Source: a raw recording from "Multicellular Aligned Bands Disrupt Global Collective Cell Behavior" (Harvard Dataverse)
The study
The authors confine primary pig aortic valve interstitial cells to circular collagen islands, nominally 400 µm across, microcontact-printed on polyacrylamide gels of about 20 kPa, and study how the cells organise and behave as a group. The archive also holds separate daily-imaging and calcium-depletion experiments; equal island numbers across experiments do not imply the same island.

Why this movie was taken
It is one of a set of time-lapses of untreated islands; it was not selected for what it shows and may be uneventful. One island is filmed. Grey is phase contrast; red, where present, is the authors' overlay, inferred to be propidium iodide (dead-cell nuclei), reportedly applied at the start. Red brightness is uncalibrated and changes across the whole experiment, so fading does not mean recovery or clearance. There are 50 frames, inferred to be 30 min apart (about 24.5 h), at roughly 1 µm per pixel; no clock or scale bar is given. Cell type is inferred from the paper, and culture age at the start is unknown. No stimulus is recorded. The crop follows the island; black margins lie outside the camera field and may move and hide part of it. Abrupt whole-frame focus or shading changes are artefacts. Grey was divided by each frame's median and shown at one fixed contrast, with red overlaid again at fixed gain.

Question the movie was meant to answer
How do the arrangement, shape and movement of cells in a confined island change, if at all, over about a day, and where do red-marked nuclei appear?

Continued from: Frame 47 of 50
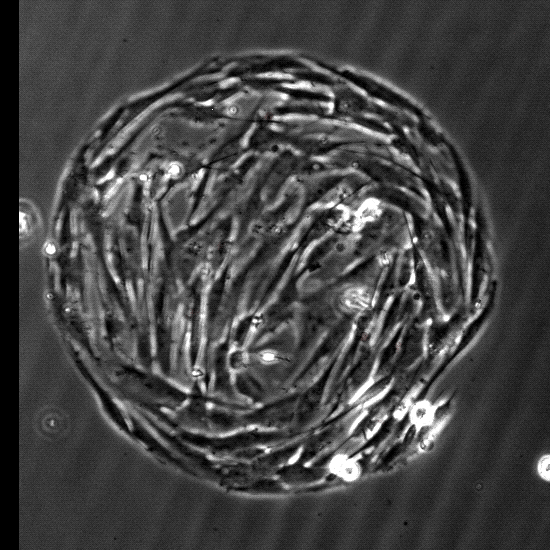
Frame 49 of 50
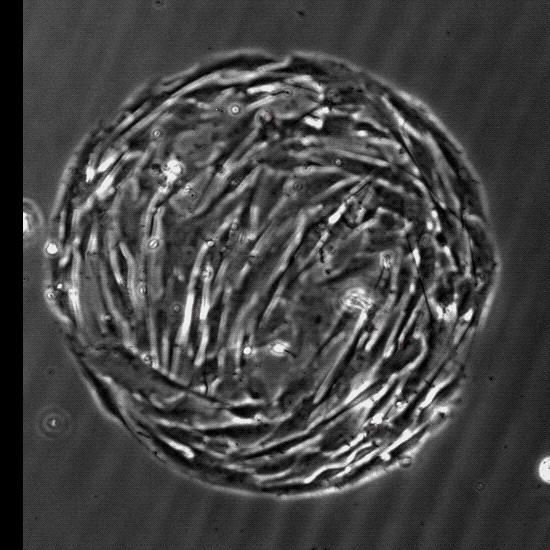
The sheet completes its lower-right divisions and largely refills the notch there. The lower-right sphere becomes two touching lobes within half an hour, confirming mitosis rather than a displaced cell; by the next frame thin cells run along the rim in its place. The lower-rim pair elongates along the edge, then also flattens. As these cells respread, the margin moves outward, leaving only a shallow indentation, so daughters probably help to reseal the rim, along with cells sliding over adhesive collagen.

The upper-right lobed cluster flattens within half an hour, favouring daughters over blebbing. A refractile oval appears beneath the upper-right rim, then gives way to flatter cells; this is probably another mitosis, with its split unseen. A small step opens at the top rim.

The lower-interior patch remains cell-poor. Its refractile body persists while the fine processes around it retract or thin, weakening my recolonisation reading. Interior bundles stay diagonal inside the circumferential rim. Propidium iodide still marks the same six nuclei and no others.

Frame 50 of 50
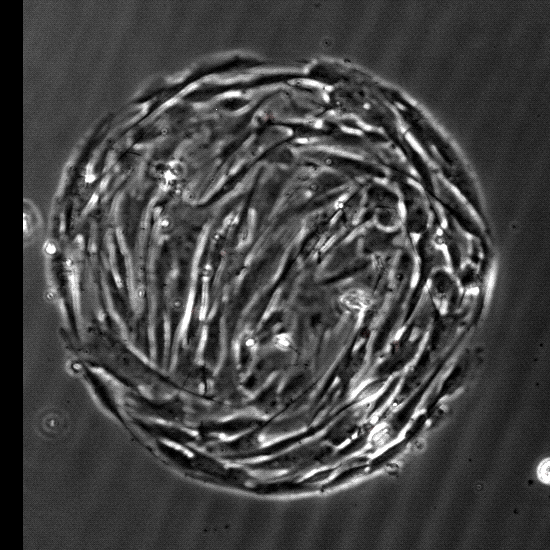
The sheet ends the movie still remodelling its edge, with no clear new mitotic sphere. At the top rim, both lips of the small step draw apart, the right-hand cell's near end retreating by about 20 µm and the left-hand tip by about half that. At lower right, rim cells draw into a straighter margin with thin processes frayed outside it, so the refill I described was incomplete. Tension along aligned cells probably contributes, although cell migration could do the same. A granular oval body near the lower-right rim lies beside one of the old propidium iodide marks; it could be a rounding cell or carried debris.

Short processes now show along the left and lower borders of the interior patch, which may mean cells are re-entering or that sharper focus reveals flat ones already there. Focus may likewise explain the dark, ring-bordered bodies at right.

Over about a day, repeated division and transient rim gaps left the confined sheet intact, with diagonal interior bundles inside a circumferential rim. All six propidium iodide-marked nuclei remain on the island, one probably carried from the upper-left periphery to the interior, and no lasting seventh appears. Deaths too weakly stained to show cannot be excluded.

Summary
Valve interstitial cells form a contractile, proliferating sheet held together by cell–cell and collagen adhesions; tension probably reshapes it while adhesive collagen limits its spread. At 0 h the nearly confluent island already has curved rim cells and broader interior cells that mostly share one axis. Divisions are seen from the first hours, burst at about 3–4.5 h, then recur until about 24 h, with a quiet hour near 16 h. Cells round, sometimes visibly split, and flatten, usually within 0.5–1.5 h. Rim gaps open from 6 h and repeatedly close: upper-right notches by about 8 h and 12 h, a right-hand gap bridged and then refilled at about 16–17 h, and another upper-right notch sealed at 22–23 h. A cell-poor interior patch, probably bare collagen, appears by about 20 h and shifts its borders. At 24.5 h, narrower, more crowded cells lie in diagonal bundles inside a circumferential rim, although sharper focus exaggerates their distinctness. The sheet remains intact, with small edge defects.

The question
This movie answers most of it. The basic arrangement persists: rim cells follow the boundary and interior bundles run across the disc (frames 1, 21, 33, 50). Interior alignment, on a scale from 0 (random) to 1 (parallel), stays near 0.6 for about 14 h and then rises to about 0.75 at similar focus, so order is present at the start and tightens modestly. Cells look narrower and more crowded, but were not counted. Movement is local, through division, respreading, sliding along the rim and temporary edge retraction (frames 13–18, 31–35, 42–45), without whole-sheet rotation. Propidium iodide marks five nuclei on the island in frame 1, four peripheral and one interior; a sixth body at the lower rim by frame 7 could be new or displaced. The signal is lost in frames 21–25, as in other islands of the set, and returns faintly at frame 26 as six marks that persist to the end. No lasting seventh appears, so no later death is seen, although dye given once at the start could miss one. Neighbours probably carry the marks: the upper-left one ends in the interior and one of the lower-right group ends well inside the rim.

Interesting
1. Gaps recur at the upper-right rim, where interior bundles converge (frames 13, 21, 42). Bundle tension may focus there, with mitotic rounding loosening contacts; patchy collagen is an alternative. Confidence in recurrence is high, in cause low. Traction microscopy, laser cutting of bundles, myosin inhibition and collagen labelling could separate these.

2. Several daughter pairs lie along the edge or their bundle and re-extend there (frames 10, 23, 42–45). Shape or tension may orient spindles, helping proliferation preserve alignment; in other cultured cells, retraction fibres guide the spindle and daughter respreading [PMC7614879]. Confidence is moderate, because many splits were missed and pairs can rotate. Imaging chromosomes and spindles every few minutes, with altered cell shape or tension, would test it.

3. Propidium iodide-marked nuclei travel tens of micrometres and are still on the island a day later. One reverses along the rim within a spindle-shaped outline (frames 7–18), and two at lower right move up and back along aligned cells (frames 26–36). Live cells may drag or engulf corpses. Confidence is high for transport, low for engulfment. Membrane labelling, confocal sections and a phagosome acidification reporter would distinguish them.

